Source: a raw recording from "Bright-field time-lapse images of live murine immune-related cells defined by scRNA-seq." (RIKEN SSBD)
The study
The depositors filmed single live mouse cells in bright field, isolated each with an automated cell picker and profiled it by single-cell RNA sequencing, which gave its type. One set covers three cell lines (T cell, leukemia, hematopoietic progenitor); another covers primary blood CD4+ T, CD8+ T and B cells.

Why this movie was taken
It is one of many recordings in a collection linking label-free images to sequencing-defined cell types, and was not chosen for any event. It shows one cell typed as the leukemia line, apparently imaged in a mixture of the three lines (inferred from the file name). Nikon Ti2-E, 20x objective, one focal plane, transmitted light; grey levels are optical contrast and depend on focus, with no reporter. 30 frames, 1 min apart, 0 to 29 min. The field is a 32 x 32 µm crop, enlarged 4x to 400 x 400 px (0.08 µm per pixel), so fine detail is limited by the original 0.32 µm pixels. Contrast is fixed. The crop appears re-centred on the cell in each frame (inferred), so travel cannot be measured. No treatment or control is recorded; medium, temperature and substrate are unknown.

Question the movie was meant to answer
What do the outline, surface and internal texture of this cell look like over 29 min, and do they change?

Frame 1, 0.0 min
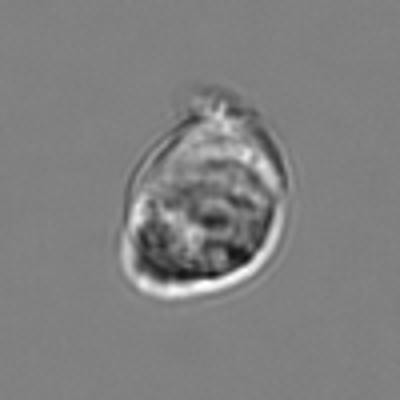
This is a single mouse leukemia-line cell, a blood-lineage cell that in culture normally lives loosely attached or suspended. A thin actomyosin cortex under its plasma membrane sets the outline: contraction rounds the cell up, while local actin assembly or weakening of the cortex pushes out ruffles, uropod-like tails or blebs. Inside, blast-like cells generally carry a large nucleus with nucleoli, and mitochondria and vesicles crowd into the remaining cytoplasm. With no reporter, only refractive differences and focus reveal these parts, so the movie asks how shape, surface and texture vary over half an hour in a cell whose identity comes from its RNA.

At the start the cell is polarized rather than round. It is about 13 µm wide and 16 µm long, with a broad, smooth base tapering to a narrow end that carries a small, irregular tuft of membrane. That tuft could be a ruffling front, a trailing uropod or clinging debris; one frame cannot tell, and the re-centred crop hides travel. The continuous, sharp margin suggests an intact membrane, and no blebs ring the body. The coarse texture toward the base probably reflects packed organelles, and the dark central spot may be a nucleolus, although no nuclear boundary is clear.

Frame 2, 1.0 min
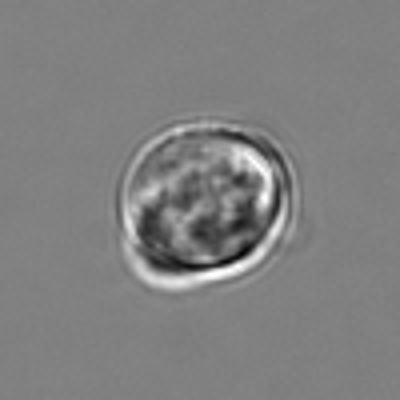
Within a minute the cell has drawn in its narrow end and become rounder: the tapered end and its membrane tuft are gone, and the length has fallen from about 16 to between 14 and 15 µm while the width has barely changed. Judged against the faint background pattern, which stays put while the crop follows the cell, the base kept its place to within about half a micrometre while the opposite end withdrew about 3 µm. Probably the cortex pulled the protrusion in as its actin disassembled, with myosin tension driving the cell toward a sphere. Losing tuft and taper together makes clinging debris less likely and favours a protrusion of the cell itself, though ruffle and uropod remain indistinguishable. A loosely held cell could also have tipped about its base, pointing its narrow end along the optical axis; the sampling is too coarse to separate the two.

Polarity is not wholly lost, because the base keeps the steeper, heavier edge it had at 0 min. The internal texture has been reshuffled into scattered dark patches, and the central spot can no longer be followed, so its reading as a nucleolus is weaker. Organelle flow during retraction, rotation or a focal shift could each do this. The margin stays continuous, with only a low shoulder on one side of the base and no ring of blebs.

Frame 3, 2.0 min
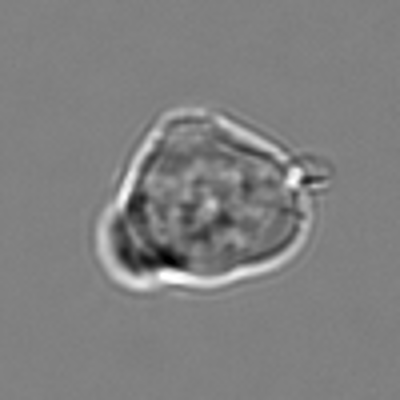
The cell has left its rounded state, spread and shifted toward a new protrusion, with a small, pointed tuft on its advancing side and a broad lobe almost opposite. Its body now spans about 17 µm instead of 14, its outlined area has grown by about a quarter, and the margins between the corners are straightened, as if the cortex were stretched between them. Against the fixed background pattern, the cell's centre moved about 3 µm toward the tuft, so the tuft was at the front during this minute, unless the stage itself moved.

The lobe, about 5 µm across, stands out where the low shoulder sat at 1 min. It is smooth-edged, and its outer margin drew in by about 1.5 µm instead of advancing, while the far side moved forward 5 µm or more. A body pulling away from a lagging, uropod-like rear therefore fits better than a bleb or pseudopod pushed outward. A faint arc separates the lobe from the body, perhaps the edge of the organelle-rich cytoplasm or nucleus, or an old cortical boundary. The tuft resembles the one at 0 min, so it may be regrown or tilted back into view.

The finer, lower-contrast texture and the larger outline both fit flattening, though focus could also alter the texture.

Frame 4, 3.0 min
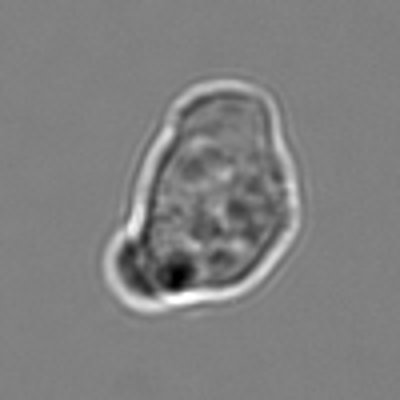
The cell has shifted its long axis, pushing out a broad, rounded cap from the blunt corner it had at 2 min while drawing in its flanks. It now measures about 19 to 20 µm from the cap to the lobe, and its body has narrowed to roughly 13 µm. Against the fixed background pattern the cap's margin advanced about 5 µm, the lobe end drew in about 1.5 µm, and the cell's centre moved about 3 µm toward the cap. The outer 3 to 4 µm of the cap is smooth and almost free of granules, as expected where cortical actin excludes organelles, or where cytosol has filled a bleb; one-minute sampling cannot separate these.

The lobe persists at the other end, slightly more compact and still set off by its arc. It trails again although the front has changed place, which strengthens the reading as a uropod-like rear. In other cells blebs typically retract within one to two minutes (PMC4632591), so a bleb would have to be a slow one. The tuft has vanished, and the front has moved from its site to the cap, though rotation could contribute. The round, dark spot of 2 to 3 µm beside the lobe could be a vacuole, dense organelles or a focus effect.

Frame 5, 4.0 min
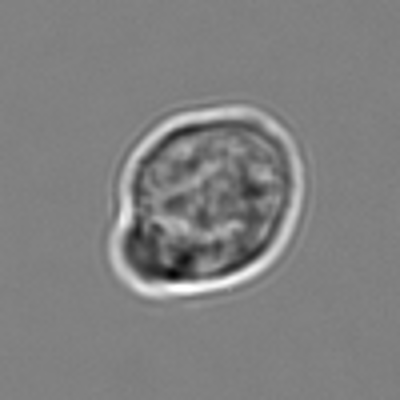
The cell has drawn its cap back in and become rounder, shortening from about 20 to 17 or 18 µm along the lobe axis while its flanks smooth into an even curve. The cap's margin withdrew about 3 µm but the cell widened by no more than about half a micrometre, and its outlined area fell by nearly a tenth. Cortical tension probably pulled the cap's cytoplasm back into the body, much of it into height rather than into the flanks; a partial roll that tipped the cap out of view could contribute. The cap lasted no more than about two minutes, so it did not become a stable front.

The lobe persists but is merging with the body: its neck has opened to a shallow notch on one side, and the arc across its base is no longer distinct. That fits a uropod-like rear relaxing, or a slow bleb being reabsorbed as its old cortical boundary breaks down; an arc that was only the organelle-rich edge could also fade through mixing.

The dark spot has given way to two smaller ones, which argues against a single stable vacuole, although focus or rotation could do the same. The stronger texture fits a thicker, rounder cell or a focus change.

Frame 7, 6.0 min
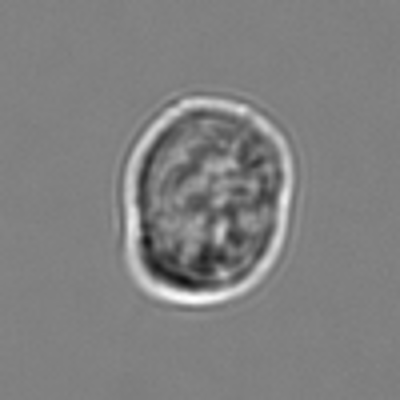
The cell has absorbed its lobe and settled into a smooth oval, after briefly putting its tuft back out at 5 min. The lobe's notch shallowed and then almost disappeared as that end broadened into a rounded base, leaving a cell about 17 µm long and 13 µm wide with slight waists on its flanks. Cytoplasm probably flowed back as the neck relaxed. The lobe stood out for only about three to four minutes, so it was not a stable uropod, though a slow bleb and a transient rear both remain possible.

The tuft, roughly 4 µm across, rose nearly opposite the lobe, as at 2 min, and was gone within a minute, leaving a flattened stretch of margin. Because the lobe stayed in profile when the tuft appeared, local actin-driven ruffling now looks likelier than rolling, although a small tilt could still contribute. The organelle texture rearranged again, and the dark spots cannot be followed as lasting structures.

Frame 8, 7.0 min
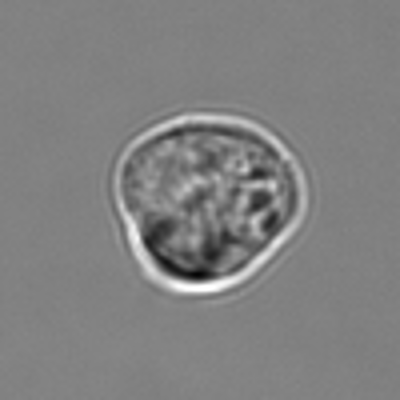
The cell has shortened along its lobe axis and bulged sideways, going from about 17 by 13 µm to roughly 14.5 µm long and 15.5 µm wide. The end opposite the lobe withdrew a little over 2 µm while the former lobe end kept its place, and the outlined area fell by only about 7%. Cytoplasm was therefore probably displaced from the far end into the flanks by cortical tension, with slight thickening; a partial roll could give a similar profile.

The former lobe end is again the narrower one, bounded by a shallow concavity on one flank and a straightened margin on the other, and it still carries the steepest edge. Some asymmetry in cortical tension or shape seems to persist there. The margin stays continuous, without the tuft or new blebs.

Three distinct dark bodies, each about 1.5 to 2 µm across, now lie along the opposite flank, where only fainter dark streaks were present before. They could be vacuoles or clustered organelles carried into the bulge, or brought into focus there.

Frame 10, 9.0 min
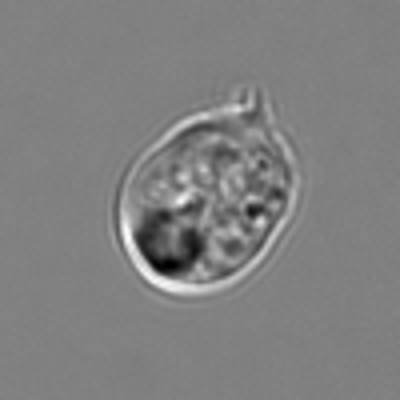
The cell has moved its protrusion twice in two minutes while its rear stayed in place, first tapering toward the flank that held the dark bodies, then drawing that point in and putting out a narrow tuft about a quarter-turn away. At 8 min it was a teardrop with a thin, faint tip, as expected of a flattened membrane sheet. By 9 min it is an oval of about 16 by 13 µm, with a forked tuft about 2 µm long. The former lobe end stayed put while the protrusion moved around the margin, so simple turning in the image plane does not explain the switch. Local actin probably disassembled at one site and assembled at another, though tilting could contribute.

At the former lobe end, a dark crescent has become a compact, mottled region about 5 µm across, present for two frames. It could be clustered organelles or a thicker, out-of-focus part of the cell. With the tuft roughly opposite, the front–rear axis seen at 2 and 5 min has returned. Neither protrusion carried the cell along: its centre moved about half a micrometre against the fixed background, so these look like exploratory protrusions without travel. The three dark bodies cannot be matched one to one.

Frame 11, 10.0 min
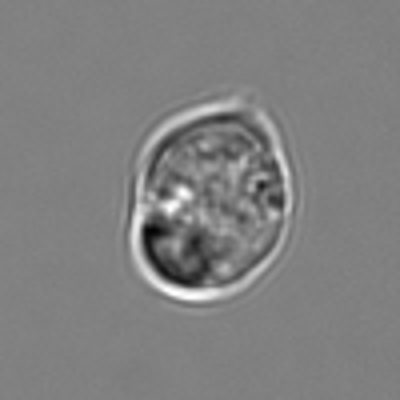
The cell has pulled in most of its forked tuft, leaving only a low point on the margin, while keeping the same front–rear axis and nearly the same size, about 16 by 12.5 µm. The tuft's actin has probably disassembled faster than it was built, letting cortical tension draw the membrane back, though a slight tilt or focus change could also hide a thin protrusion. Just beneath this end, a smooth, granule-poor rim about 1 to 2 µm deep now follows the margin; its inner arc could be the limit of the organelle-rich cytoplasm or part of the nuclear edge.

At the former lobe end, the mottled region persists for a third frame, but it is paler inside and less compact. A shallow notch has formed on the adjoining flank, beside two highly refractile granules or vesicles. Local cortical contraction could be pinching off this end again, making it a recurring asymmetry, although the lobe has not re-formed.

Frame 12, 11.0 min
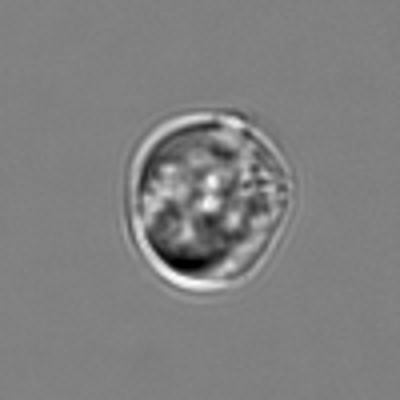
The cell has contracted and shifted its asymmetry from end-to-end to side-to-side, pulling its long axis in from about 16 to 14 or 15 µm and leaving one flank as a blunt, thin-edged point. Its outlined area fell by about a tenth. Against the fixed background, the former tuft end withdrew about 2.5 µm and the pointed flank also drew in by 1 to 2 µm. Along that flank, the margins straighten and the edge contrast weakens. A fringe about 3 µm deep, with fine granules near its tip, lies outside a rounder, coarser body. Because the flank's edge did not advance, this is probably thin cytoplasm left at the margin as the thicker body drew back, perhaps held by a weak attachment, rather than a sheet that has just spread; tilting could also bring a thinner side into view.

The opposite flank's notch has smoothed out and the tuft's remaining point is gone, so the possible pinching at 10 min did not proceed. At the former lobe end, the mottled region has given way to a dense crescent, suggesting a thick, steep edge or a focus change rather than a fixed organelle cluster.

Two bright granules now lie centrally; if they are the earlier pair, they moved inward about 2 to 3 µm, by cytoplasmic flow or rolling.

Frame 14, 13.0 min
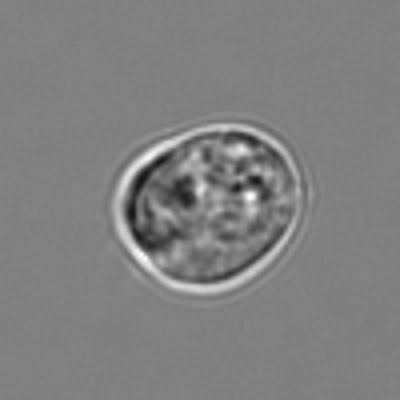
The cell has advanced past its pointed flank, elongating as the flank opposite is drawn along behind as a blunt end. By 12 min the point had relaxed into a smooth curve, and coarse streaks filled the area behind it. Those streaks may be organelles or membrane folds compacted as the thicker body filled the thin fringe. Against the fixed background, the fine-edged margin then moved forward about 3 µm in the next minute, while the far flank drew in by 1 to 3 µm. The cell's centre shifted about 2.5 µm, leaving it about 15 by 12.5 µm with a shallow concavity on one shoulder. The blunt end is therefore probably a contracting rear rather than a bulge, though tilting could add to its shape.

The dark crescent has shifted from the former lobe end to this blunt end, supporting my reading of it as a steep edge or focus effect that follows cell shape, and here it lies at the trailing end. In-plane turning could also carry it there, but the flank that lost its point still has the finer, weaker edge, so simple rotation fits poorly. No tuft or small blebs appear, and the bright granules cannot be matched with confidence.

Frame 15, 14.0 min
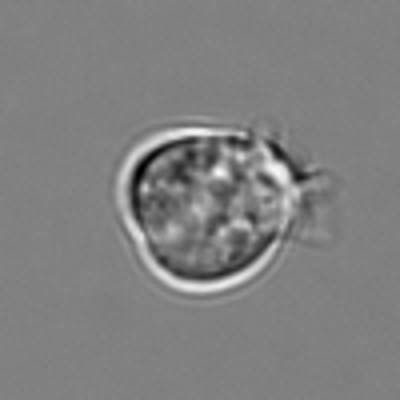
The cell has pushed out a thin, fan-like fringe from its finer-edged flank, opposite the end with the dark crescent. The fringe extends about 3 µm and is about 5 to 6 µm wide at its outer side, with faint ridges along its sides and no visible granules. Thin sheets like this in other blood cells are usually actin-driven ruffles or lamellipodia. That is the likelier reading here, since a bleb should be smooth and rounded. The cell also shifted about 2 µm against the fixed background, obliquely toward the fan's side, while the crescent end drew in by about 1 µm. This places the fan toward the front and makes a trailing, frayed rear less likely.

Beside the fan, the bright margin is interrupted by a dark band with a bright streak inside it, probably where membrane folds or lies at another height. Rupture is less likely, since the body keeps its contrast and much the same size, about 14 by 13 µm.

The protrusion arises on the flank with the weaker edge, suggesting that this side stayed favourable for assembly after the earlier point relaxed. The opposite end has rounded, with a shallow notch beside it, and the organelle texture has rearranged again.

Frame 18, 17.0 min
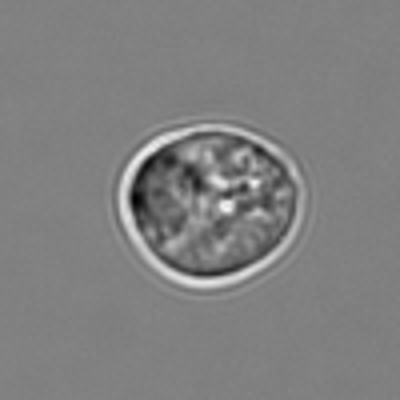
The cell has replaced its thin fan with a broad, organelle-filled cap, then rounded that cap into a smooth oval. By 15 min the fan was gone and the same flank had become a blunt end with a faint edge and fine granules almost to its margin. Either the fan was pulled in or cytoplasm advanced into its base. The cell lengthened only from about 14 to 15.5 µm, so mostly it redistributed its volume.

At 16 min a smooth rim about 1 µm deep edged part of the cap, while a dark crescent and notch marked the opposite end. By 17 min the notch had flattened and the bright margin was nearly even all round, at about 15 by 13 µm. Cortical tension probably evened out and steepened the thin side, though tilt or refocusing could contribute. The restored margin further weakens the rupture reading of 14 min.

A dark patch stays near the crescent end from 15 to 17 min but changes shape, so its identity remains open.

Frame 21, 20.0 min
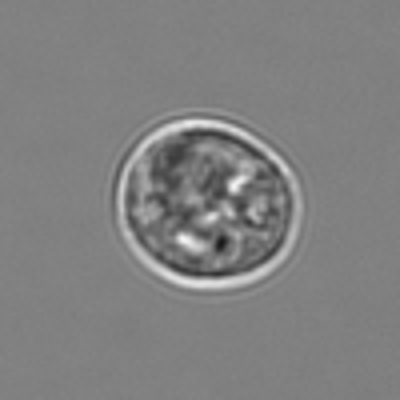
The cell has stayed rounded since 17 min, holding at about 14 to 15 by 13 to 14 µm for its quietest stretch so far. No cap, lobe or extended tuft formed, so cortical tension probably stayed fairly even while protrusive actin assembly was weak. The steep side that had marked one end faded, and by 20 min the margin was almost equally heavy all round. The one disturbance, at 19 min, was a faint, stepped stretch of margin about 4 µm long beside the former cap. It was closed and bright again by 20 min, leaving a straighter edge, so it was probably a low membrane fold, although local focus could do this. Against the fixed background the cell drifted back only about 2 µm in three minutes.

The interior kept changing. The dark crescent broke up, and its dark patch drew away from the margin. A compact dark body, if it is the same one throughout, slid along the edge and then inward, about 2 to 3 µm per minute. The rest of the texture changed too much between frames for its parts to be followed, so cytoplasmic flow, rolling and focus cannot be separated here.

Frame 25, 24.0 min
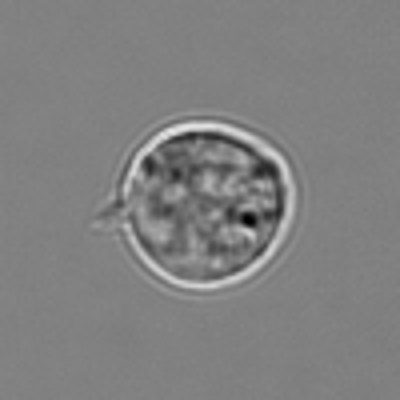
The cell has ended its quiet stretch and repolarized, first shaping a blunt, narrower end and then protruding from the broad side opposite. From 21 to 22 min one flank straightened and became slightly concave, probably under cortical tension, while coarse, dark granular material gathered in the narrowing end.

By 23 min the broad end had a smooth, granule-poor rim about 2 µm deep outside a bright inner arc, with a faint, uneven outer margin. This could be a low bleb or a thin sheet starting to spread. A minute later it was gone, the body had rounded to about 14 by 13.5 µm, and a forked tuft nearly 3 µm long stood farther along the margin. The tuft's ragged shape favours an actin-driven ruffle over a bleb there, though a trailing uropod or some tilt remains possible.

The compact dark body, if one structure throughout, moved into the narrow end at about 2 µm per minute, then inward. Because the flattened flank stayed put, cytoplasmic flow explains this better than in-plane turning.

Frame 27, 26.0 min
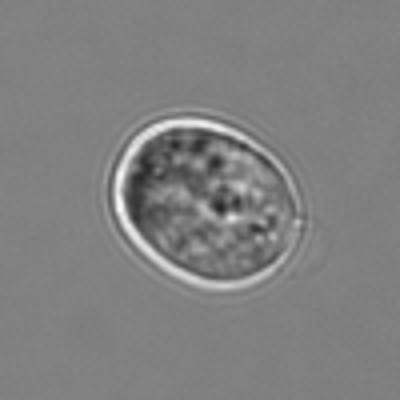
The cell has withdrawn its forked tuft and reversed its asymmetry, so the finer edge now lies at the opposite end and the cell shifts that way. By 25 min only a small point remained where the tuft stood, probably because its actin had disassembled and cortical tension drew the membrane in, while the opposite margin had become faint. A minute later the cell had lengthened by about 1 µm, to nearly 16 µm, and narrowed slightly to between 12 and 13 µm. A steep edge with a dark crescent now caps the former tuft end, and fine granules reach close to the faint end, which carries a tiny nick or membrane point but no extended ruffle. Against the fixed background, the faint end advanced nearly 3 µm while the crescent end drew in about 1.5 µm. Contraction at the old protrusion with a thin front opposite fits this best; rocking about the cell's short axis could swap the edges too, but would not by itself be expected to carry both ends the same way.

The compact dark body moved inward at roughly 2 to 3 µm per minute, looked round at 25 min, then gave way to two or three smaller spots. A cluster of vesicles or organelles now seems likelier than one stable vacuole, though focus could change its appearance.

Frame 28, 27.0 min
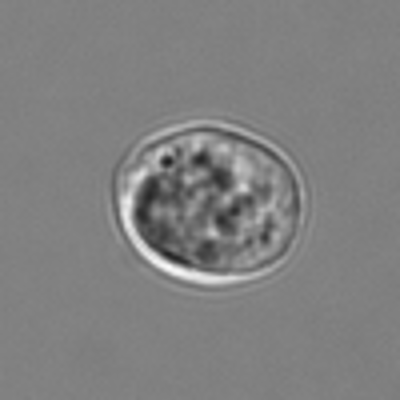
The cell is relaxing its elongated shape and probably starting a thin protrusion from one shoulder of the end that carried the dark crescent. It has shortened by about 1 µm, to roughly 15 by 13 µm. On that shoulder the steep edge has given way to a faint outer margin, about 1 to 2 µm outside a bright inner arc. This resembles the rim at 23 min, and could be a low bleb or a sheet spreading by actin assembly. The steep edge now follows the neighbouring flank, which drew in by 1 to 2 µm against the fixed background as the cell's centre moved a similar distance, obliquely toward the thin shoulder's side. The opposite end has lost its nick and regained a continuous margin, so the asymmetry set up at 26 min was short-lived.

The interior has rearranged too far for the granules to be matched reliably with those of a minute earlier, although a few central dark spots lie in similar places. Local remodelling of the margin, a partial roll or a change of tilt could each accompany this. A round, dark body about 1 µm across now stands out inside the thinned shoulder, probably a vesicle or lipid droplet brought into focus.

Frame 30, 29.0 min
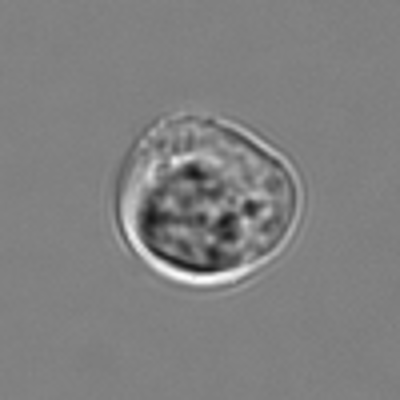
The cell has spread its thinned shoulder into a broad cap, after a brief membrane point arose and withdrew at the opposite end. At 28 min the shoulder's margin was bright and continuous again while that point, about 1 µm long, broke the far edge; by 29 min the point was gone. The cap now reaches about 3 to 4 µm beyond a bright inner arc, with fine granules, faint streaks and a weak, beaded margin. Its outer edge advanced only about 1 µm over these two minutes, so part of that depth probably comes from the thicker body withdrawing behind it. The texture favours an actin-driven, ruffled sheet over a smooth bleb, though tilt could expose a thinner side. The steep edge stays opposite, and the straightened flank beside the cap suggests cortical tension.

The round dark body faded at 28 min and cannot be identified now, so flow or focus could explain its loss.

Over 29 min the cell repeatedly remodelled its outline and texture, often within a minute, without visible division or sustained blebbing. Its individual protrusions were short-lived, but its steep side turned only gradually over roughly the first 19 min, with the protrusions on the other half, before fading and re-forming elsewhere. A rear therefore outlasted the fronts. Against the fixed background it wandered, ending about 7 µm from its start, so it was motile but made little net progress, assuming the stage held still.

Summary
This leukemia-line cell probably changes shape through competition between a contractile actomyosin cortex, which rounds it, and local actin assembly or cortical weakening, which pushes membrane out. It began tapered, with a tuft opposite a broad base (0 min), and drew that end in by 1 min. By 2 to 3 min it had spread, its outlined area rising by about a third, and moved about 3 µm per minute, first toward a tuft and then toward a short-lived cap, leaving a lobe at its rear and stretching to about 19 to 20 µm. The lobe was absorbed by 6 min, and tufts came and went at 5 and 9 min. The cell contracted at 11 min, leaving a thin, granular flank, then advanced 2 to 3 µm per minute toward that side and put out a ridged fan (12 to 14 min). It was quietest from 17 to 20 min, smooth and rounded while its texture kept changing. It later protruded a forked tuft (24 min), reversed its asymmetry (26 min) and ended with a thin, ruffled cap (29 min). Tilting or rolling could explain part of these changes.

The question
The movie answers this largely for the outline and partly for the rest. The outline clearly changes, from tapered (0 min) to lobed (3 min), pointed (11 min), nearly round (20 min) and capped (29 min). The surface alternates between a smooth, continuous margin (4, 20 min) and ragged or thin protrusions (0, 14, 24, 29 min). The interior stays coarse and granular, but after one minute its pattern is hardly more alike than between unrelated times, and no nucleus or lasting organelle can be identified. How much of the texture and edge change reflects focus or tilt remains unresolved. A faint background pattern stays fixed as the crop follows the cell, so travel can be estimated: the cell wandered and ended about 7 µm from its start. This assumes a steady stage, and includes movement of its centre through shape change. One cell cannot show what is typical of the line.

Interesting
1. Small tufts recur (0, 2, 5, 9, 24 min), usually vanishing within a minute or two. They could be bursts of excitable actin assembly at an exploratory front. The cell moved toward the tuft at 2 min and the fan's side at 14 min, yet barely travelled with the protrusions of 8 and 9 min, and over the whole movie its steps were not reliably directed away from the steep side. In one other recording of this line a cell travelled about 13 µm toward its tufts with a lobe trailing. Confidence is moderate that the tufts belong to the front, low on mechanism. Film F-actin and myosin in 3D every few seconds, with and without Arp2/3 inhibition.

2. One steep, often dark-edged side persisted while protrusions changed. It held nearly the same place from 0 to 10 min, swung gradually by 13 min, and faded by 20 min; the tufts, point and fan all arose on the other half. The lobe formed there as the body pulled away, its margin receding rather than advancing. This could be a contractile, uropod-like rear that outlasts short-lived fronts; some human chronic lymphocytic leukemia cells polarize spontaneously into front and uropod (PMC7010256). A tilted, wedge-shaped cell would look similar. Confidence is moderate in the pattern, low in the cause. Measure height by z-stacks or quantitative phase imaging, with a uropod marker and stage coordinates.

3. The interior rearranged within a minute even while the outline was quiet (17 to 20 min), with one dark body apparently moving at 2 to 3 µm per minute. Cytoplasmic flow could continue without protrusion, or the cell could roll or shift in focus. Confidence is moderate that the pattern changes, low on why. Track labelled organelles, nucleus and surface beads together, at intervals of a few seconds, then inhibit myosin or microtubules.

